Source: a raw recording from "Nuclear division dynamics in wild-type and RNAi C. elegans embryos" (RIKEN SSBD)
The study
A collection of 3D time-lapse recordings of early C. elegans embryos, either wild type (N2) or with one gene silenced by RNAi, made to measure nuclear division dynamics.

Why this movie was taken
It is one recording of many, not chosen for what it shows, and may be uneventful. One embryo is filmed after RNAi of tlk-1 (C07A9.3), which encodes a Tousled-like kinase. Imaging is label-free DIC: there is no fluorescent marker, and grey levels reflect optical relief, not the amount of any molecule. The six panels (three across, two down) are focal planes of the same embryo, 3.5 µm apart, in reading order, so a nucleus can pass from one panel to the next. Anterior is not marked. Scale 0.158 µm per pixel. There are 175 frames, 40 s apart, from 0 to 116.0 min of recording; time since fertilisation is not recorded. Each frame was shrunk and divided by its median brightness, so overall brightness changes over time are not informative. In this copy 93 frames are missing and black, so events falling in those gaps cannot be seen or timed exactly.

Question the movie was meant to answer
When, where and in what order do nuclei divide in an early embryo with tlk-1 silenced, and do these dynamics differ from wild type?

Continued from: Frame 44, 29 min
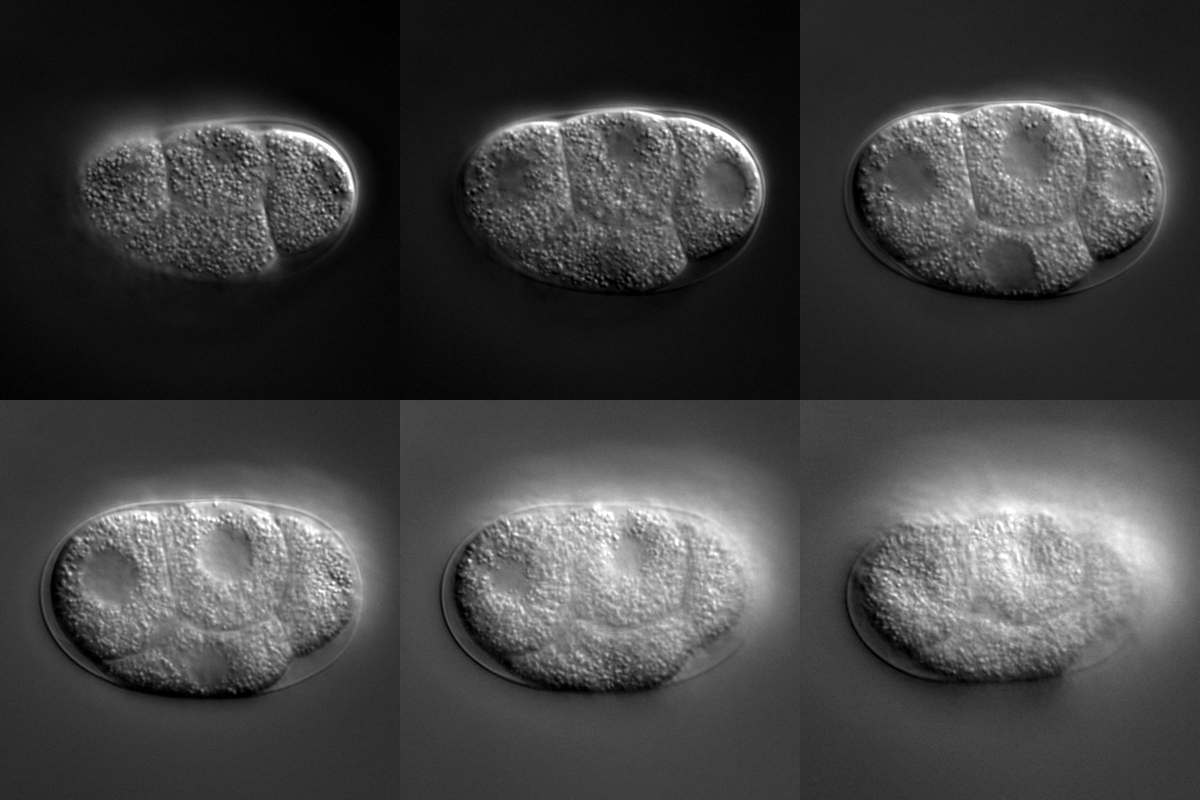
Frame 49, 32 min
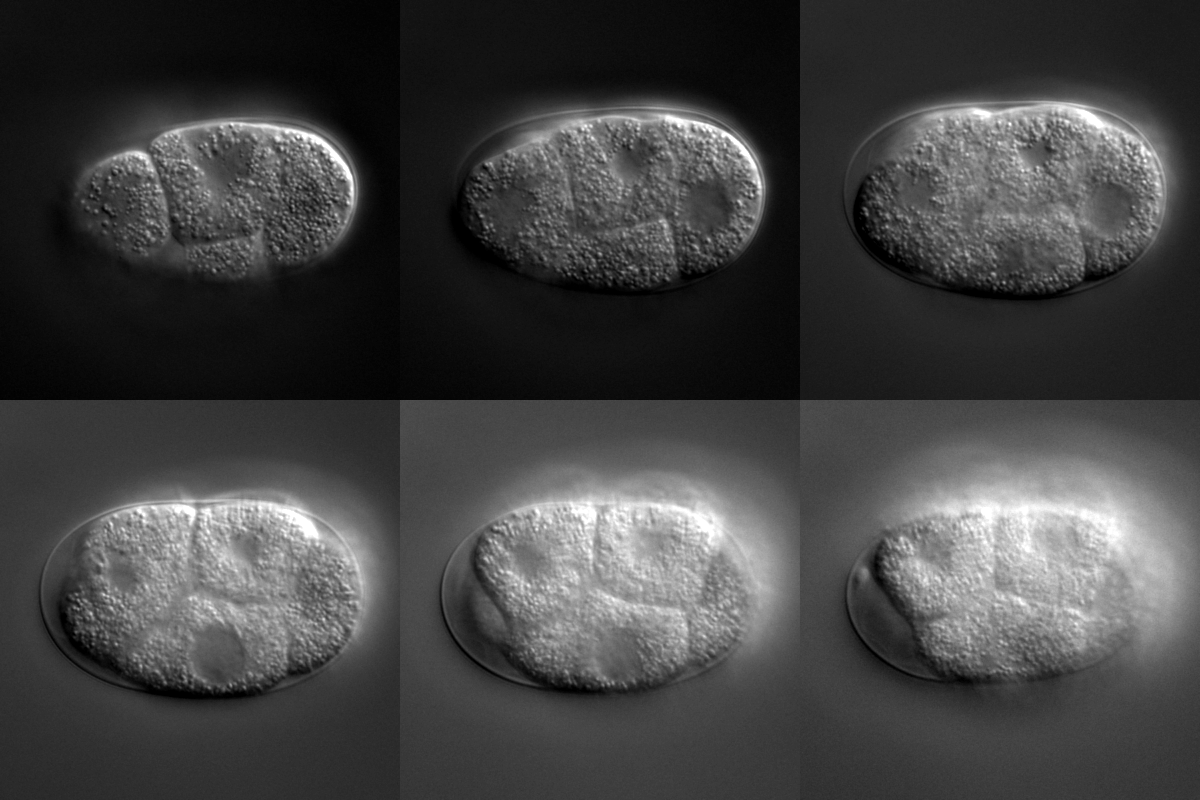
ABa and ABp have divided together, or nearly so, across the left–right axis, with EMS and P2 still in interphase or prophase. At 29 min both AB nuclei were still present, though ABp's clear, bounded area was already shrinking; breakdown, metaphase, anaphase and furrow onset therefore fell within the next 3 min. AB-derived cells now have different outlines and positions in the shallow and deep planes, and small clear areas lie at both depths where one large nucleus lay before. These are probably separating asters or re-forming nuclei. The partitions lie almost face-on, so I cannot confirm that cytokinesis is complete.

The daughters are already skewed. The shallow ABa daughter sits far anterior, while its deep sister is pushed back, opening fluid space around the polar body; the shallow ABp daughter also lies ahead of its sister. In wild type, chiral actomyosin flows tilt these spindles [PMC7394549], placing left daughters anteriorly. A wild-type embryo from this collection lying the same way round shows the same shallow-anterior skew, so the shallow side is very probably left and handedness looks normal with tlk-1 targeted.

EMS's nucleus is round again within a minute, while the cell still lies flattened under ABp, so sustained squeezing does not explain its brief angular outline.

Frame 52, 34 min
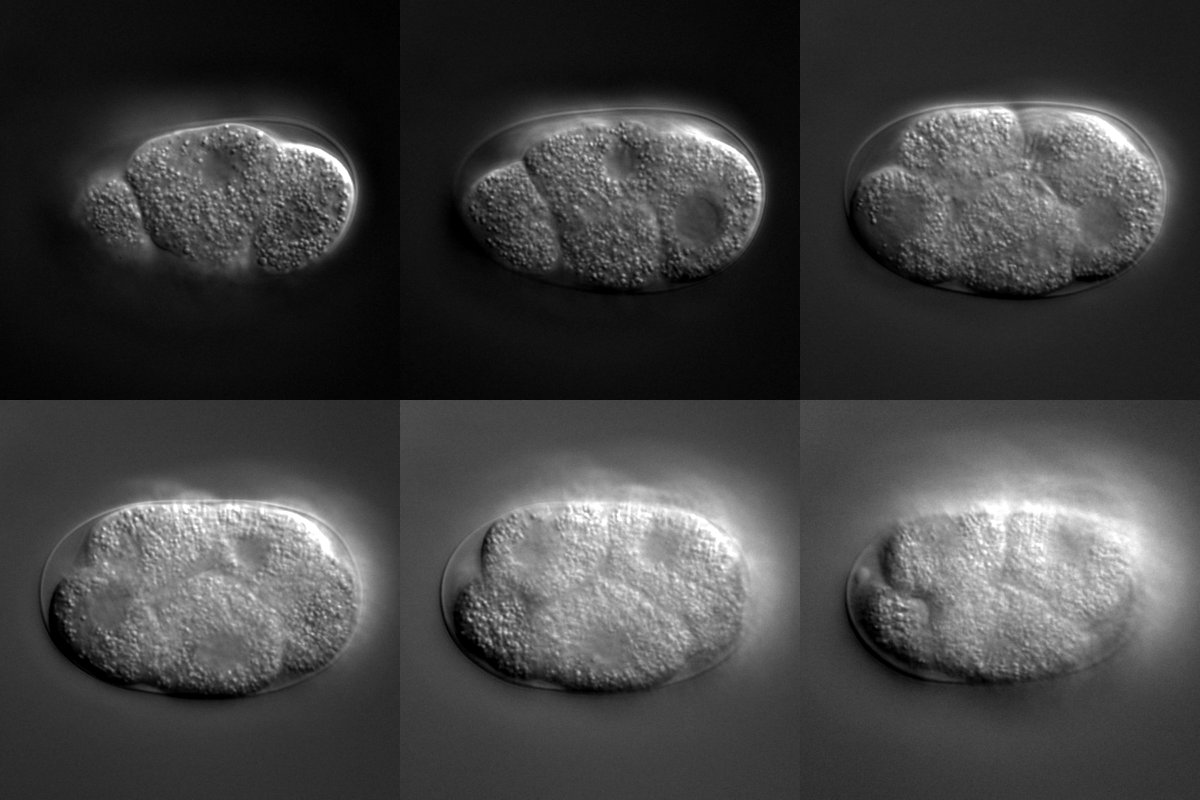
The embryo now has six cells, and the AB daughters are rearranging around EMS. ABal shifts ventrally and spreads deeper, filling much of the fluid space below ABar in the deepest plane. A clear boundary in the third and sixth planes now separates these sisters, supporting completed ABa cytokinesis. ABpl spreads ventrally over EMS: by 33 min it has replaced the EMS sliver seen in the shallowest plane. In wild type, chiral cortical flows and changing contacts produce such skewing, so this strengthens, without proving, the left-side reading of the shallow planes.

A rounded nucleus is visible in ABal by 33 min, whereas the ABp daughters still show small, vague clear areas.

EMS domes up between its neighbours and its nucleus loses its crisp edge, probably through mitotic rounding and late prophase or envelope breakdown, although displacement could contribute. P2's nucleus remains round and sharply bounded. EMS thus appears to lead P2, as in wild type, with no evident tlk-1 arrest.

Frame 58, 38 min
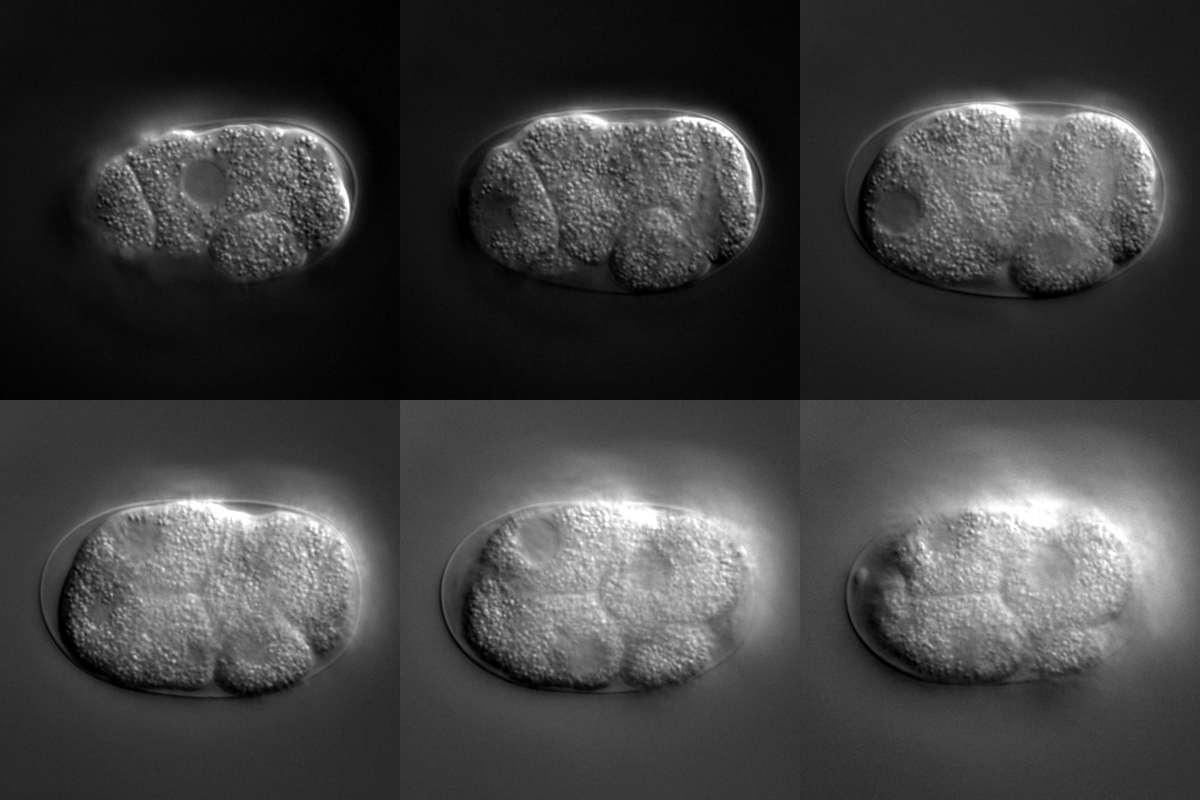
EMS has divided along the anteroposterior axis, giving a seven-cell embryo with MS in front and E behind, while P2 is now in mitosis. At 35 min EMS was lengthened, with a slight ventral indentation and separate anterior and posterior bulges, whereas P2 still had a sharply bounded nucleus. By 38 min a complete boundary separates MS from a compact, rounded E, and both have clear nuclear areas. This supports the earlier reading that EMS was entering mitosis. In wild type, Wnt/Src signalling from P2 orients this spindle and makes E the gut founder; the orientation seen here fits, but fate is not visible.

P2's round nucleus has given way to a narrow dorsoventral clear band in the second plane, probably its spindle in metaphase or anaphase. No completed C–P3 partition is visible.

ABal, ABar and ABpl now have large, rounded interphase nuclei, and ABpr's clear area has also enlarged. With tlk-1 targeted, the EMS-before-P2 order and visible nuclear reassembly remain normal.

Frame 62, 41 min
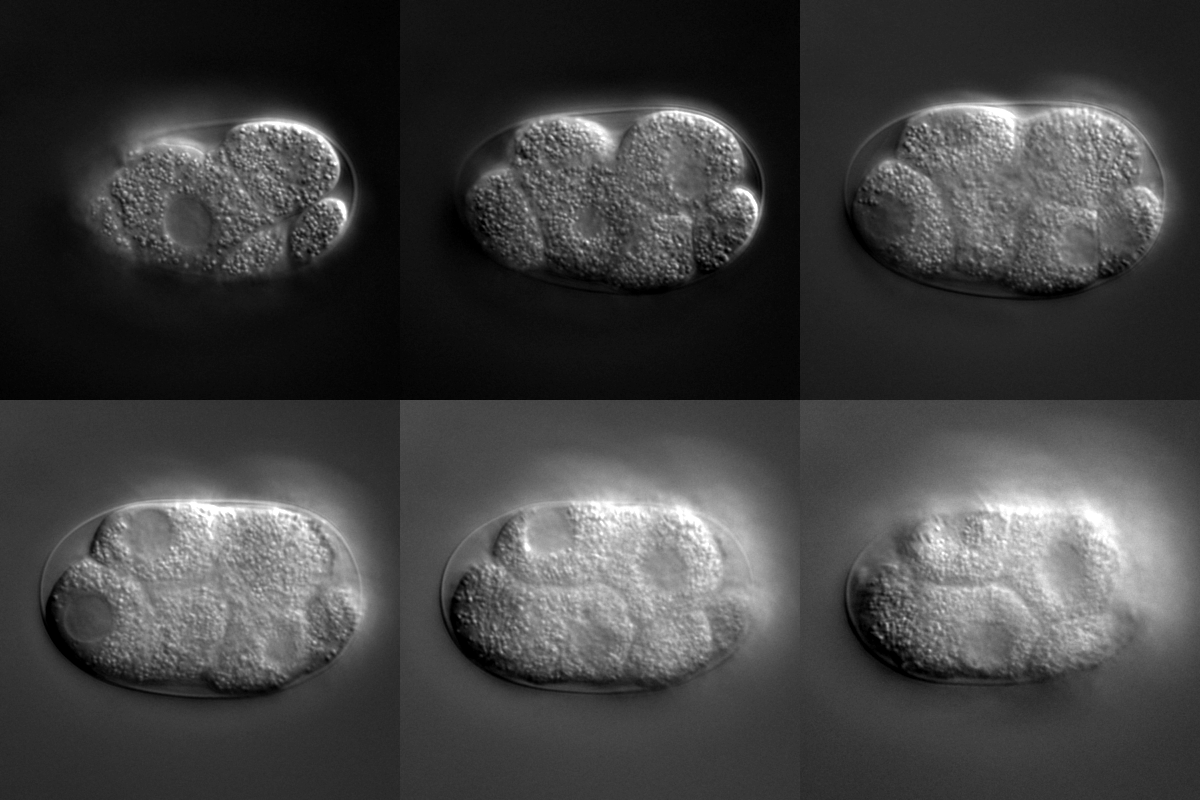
P2 has divided unequally, giving a large dorsal C and a small P3 at the ventral-posterior end, so the embryo now has eight cells. P2's narrow clear band at 38 min was therefore its spindle: by 39 min a furrow cut into the posterior cortex at right angles to it, and by 41 min boundaries enclose P3 in the shallower planes. P3 is born beside E. In wild type, P2 reverses its polarity through signalling from EMS, keeping the germline next to the gut precursor; this arrangement fits, although P granules are not visible.

ABpl's nucleus shifts ventrally as the cell moves over the flank. ABar and C bulge apart dorsally, and a cleft opens between ABar and ABal. Chiral cortical flow, cell rounding and displacement by C could all contribute. E's nucleus now lies against P3. The AB nuclei remain large and bounded, in interphase or prophase. With tlk-1 targeted, the EMS-before-P2 order is now confirmed.

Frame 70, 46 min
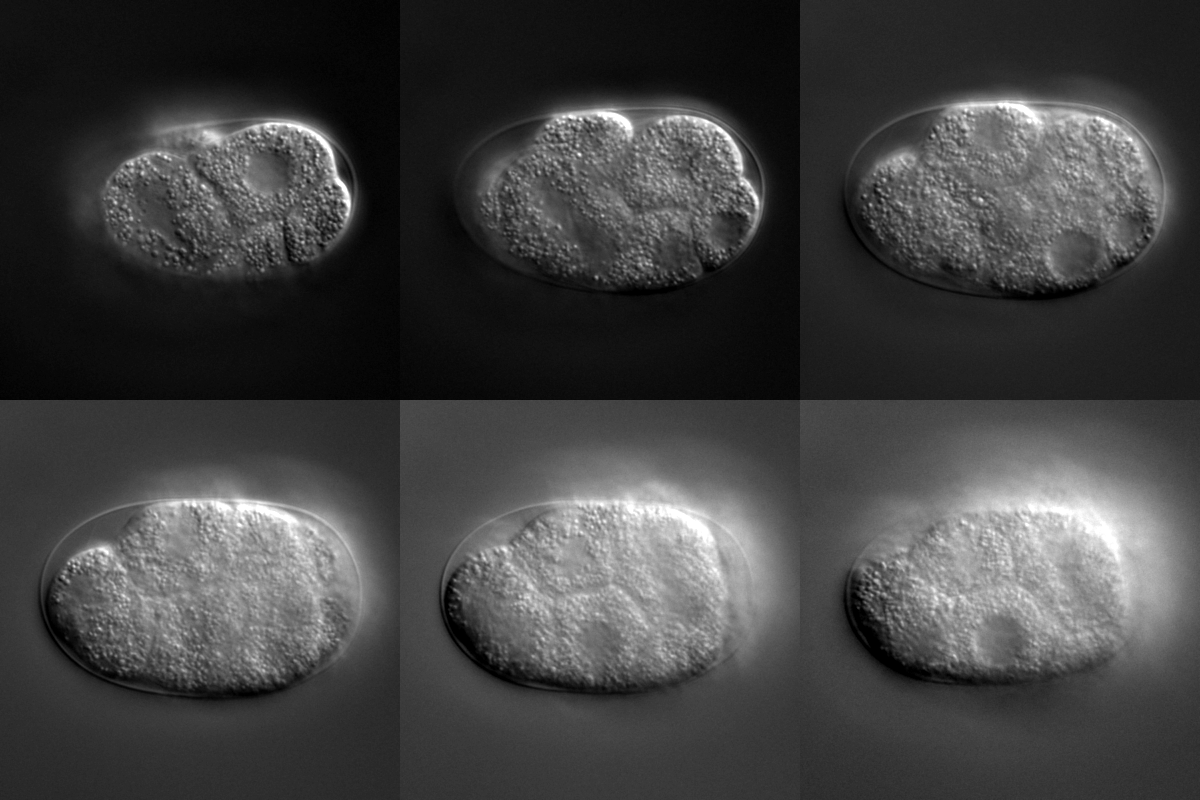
The four AB granddaughters have moved into mitosis as a group, ahead of the other cells. At 44 min ABpl was rounded and still had a large, bounded nucleus, as did ABar. By 46 min ABpl instead contains an irregular, oblique clear zone crossing the two shallow planes, probably a spindle with its asters. ABal and ABpr have also lost their distinct nuclei, while ABar retains only vague clear areas. Nuclear envelope breakdown therefore probably fell within about two minutes in all four, although I cannot rank them. I see no new partitions between daughters, so the embryo is still at eight cells.

MS and E keep round, bounded nuclei, and C and P3 have rebuilt theirs: C's is now clear in the shallowest plane, and P3's has enlarged beside E. In wild type too, the AB cells lead here and the germline lags. About 15 minutes separate this mitosis from the previous AB round, so tlk-1 RNAi has produced no obvious arrest, though a modest delay needs matched controls.

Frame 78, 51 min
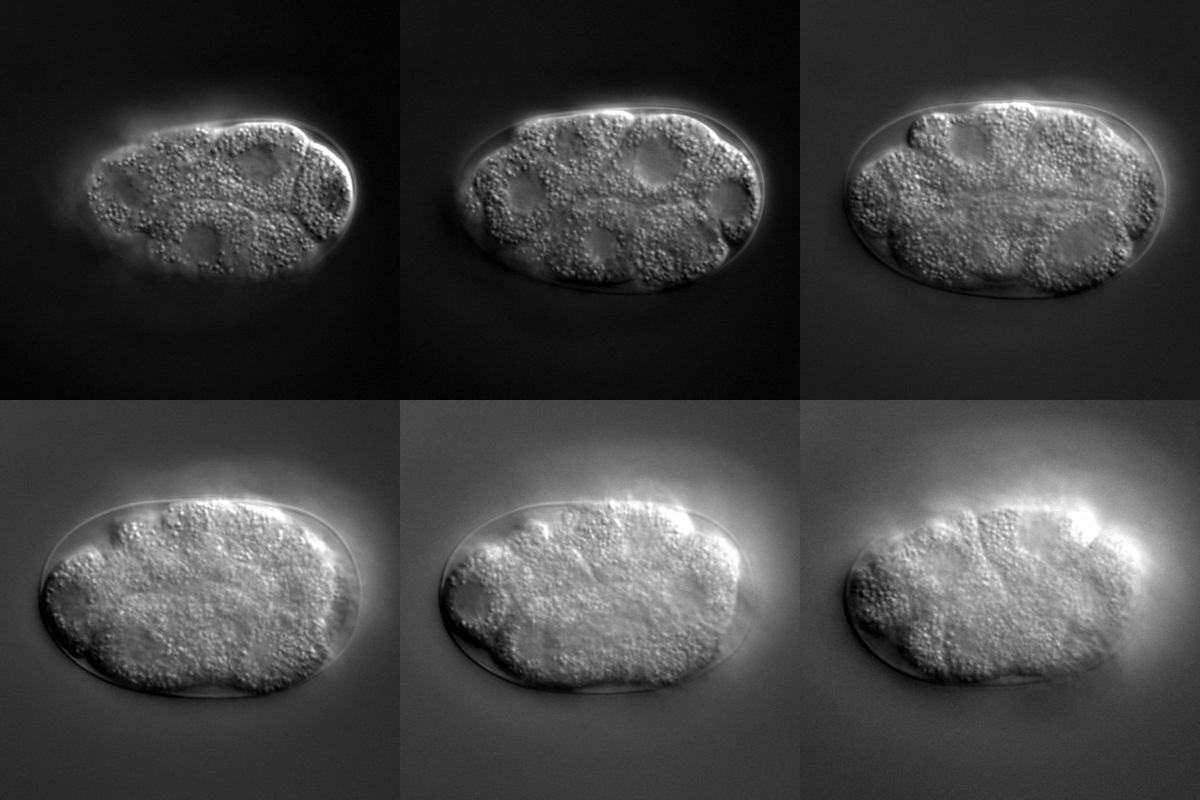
The four AB granddaughters have completed their synchronous mitosis, probably making twelve cells, although I cannot trace every pair through the deeper planes. By 48 min new boundaries and clefts separate cells anteriorly, dorsally and along the ventral flank, so the oblique clear zone in ABpl at 46 min was indeed a late-mitotic spindle. Single rounded nuclei then enlarge in the visible daughters through 51 min. A deep notch between the anterior cell and its ventral-flank neighbour closes over the same period, probably as post-cytokinetic tension relaxes and adhesion spreads their contact.

MS now appears to enter mitosis: its round nucleus, clear at 48 min, becomes faint at 49 and is no longer distinct by 51. Displacement out of focus remains possible. E's nucleus is still present but less sharply bounded, perhaps in prophase, whereas C and P3 retain distinct nuclei. This AB–MS/E–C–P3 ordering resembles wild type, so tlk-1 RNAi has not visibly disrupted lineage-specific timing.

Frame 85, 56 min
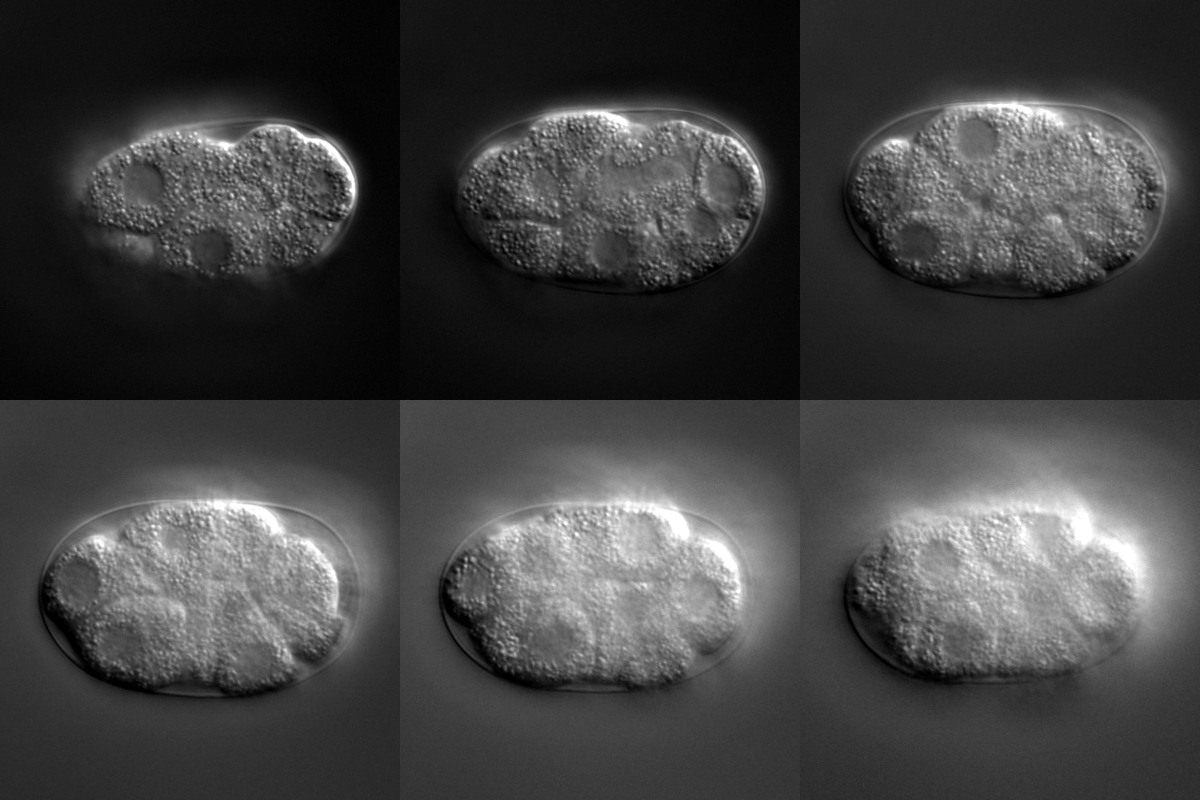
MS, E and C divide in turn while the AB cells stay in interphase. By 52 min a ventral cleft opens in the deep planes where MS's nucleus had disappeared, probably MS's furrow, and E's nucleus has become an oblique clear zone running from shallow posterior to deep, fitting a spindle. By 54 min boundaries separate two E daughters, a shallow posterior cell beside P3 and a deeper, more anterior one, and by 56 min each has a rounded nucleus. They are probably Ep and Ea, the two gut precursors.

C, the somatic sister of P3, follows. It keeps a round, bounded nucleus until 54 min. By 56 min an elongated clear zone replaces it along the anteroposterior axis in the second plane, and a dorsal notch indents the surface over the middle of that zone. This fits anaphase with a cleavage furrow beginning.

The visible AB nuclei remain single and bounded. At the posterior pole P3 keeps a large oval nucleus beside Ep's smaller one, so P3 is the last of its generation to divide, as in wild type. With tlk-1 targeted, lineage order still looks intact.

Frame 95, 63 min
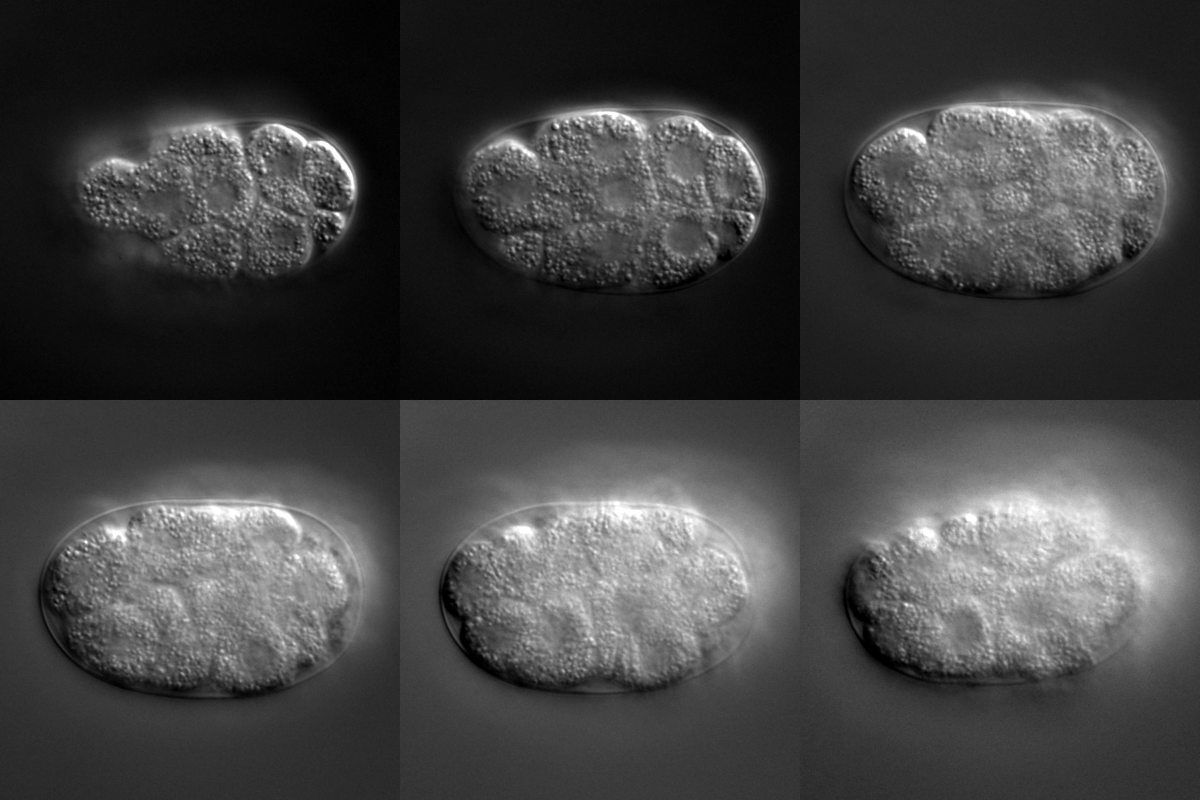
C and then P3 complete division, and the AB cells begin another synchronous mitosis. By 58 min a deep cleft cuts through the middle of C's former spindle zone. Nuclei re-form on both sides by 59–61 min, in Ca in front and Cp behind.

P3's large oval nucleus, still bounded at 58 min, becomes a narrow dorsoventral clear band at 61 min, probably its spindle. By 62 min boundaries enclose a larger dorsal cell and a small ventral one beside Ep. P3 has therefore divided unequally into D and P4, the germline founder. The small cell arises by splitting P3 itself, which rules against a stray polar body. Ep's sharply bounded nucleus alongside remains in interphase, fitting the gut lineage's slower cycle.

The AB cells round up at 59–61 min with large nuclei. By 62–63 min most of these have become vague clear areas, and an anterior cell is being pinched apart on the shallow side, so some are already in cytokinesis. This comes roughly 16 minutes after the previous AB mitosis, as in a wild-type recording from this collection, so tlk-1 RNAi has caused no obvious arrest.

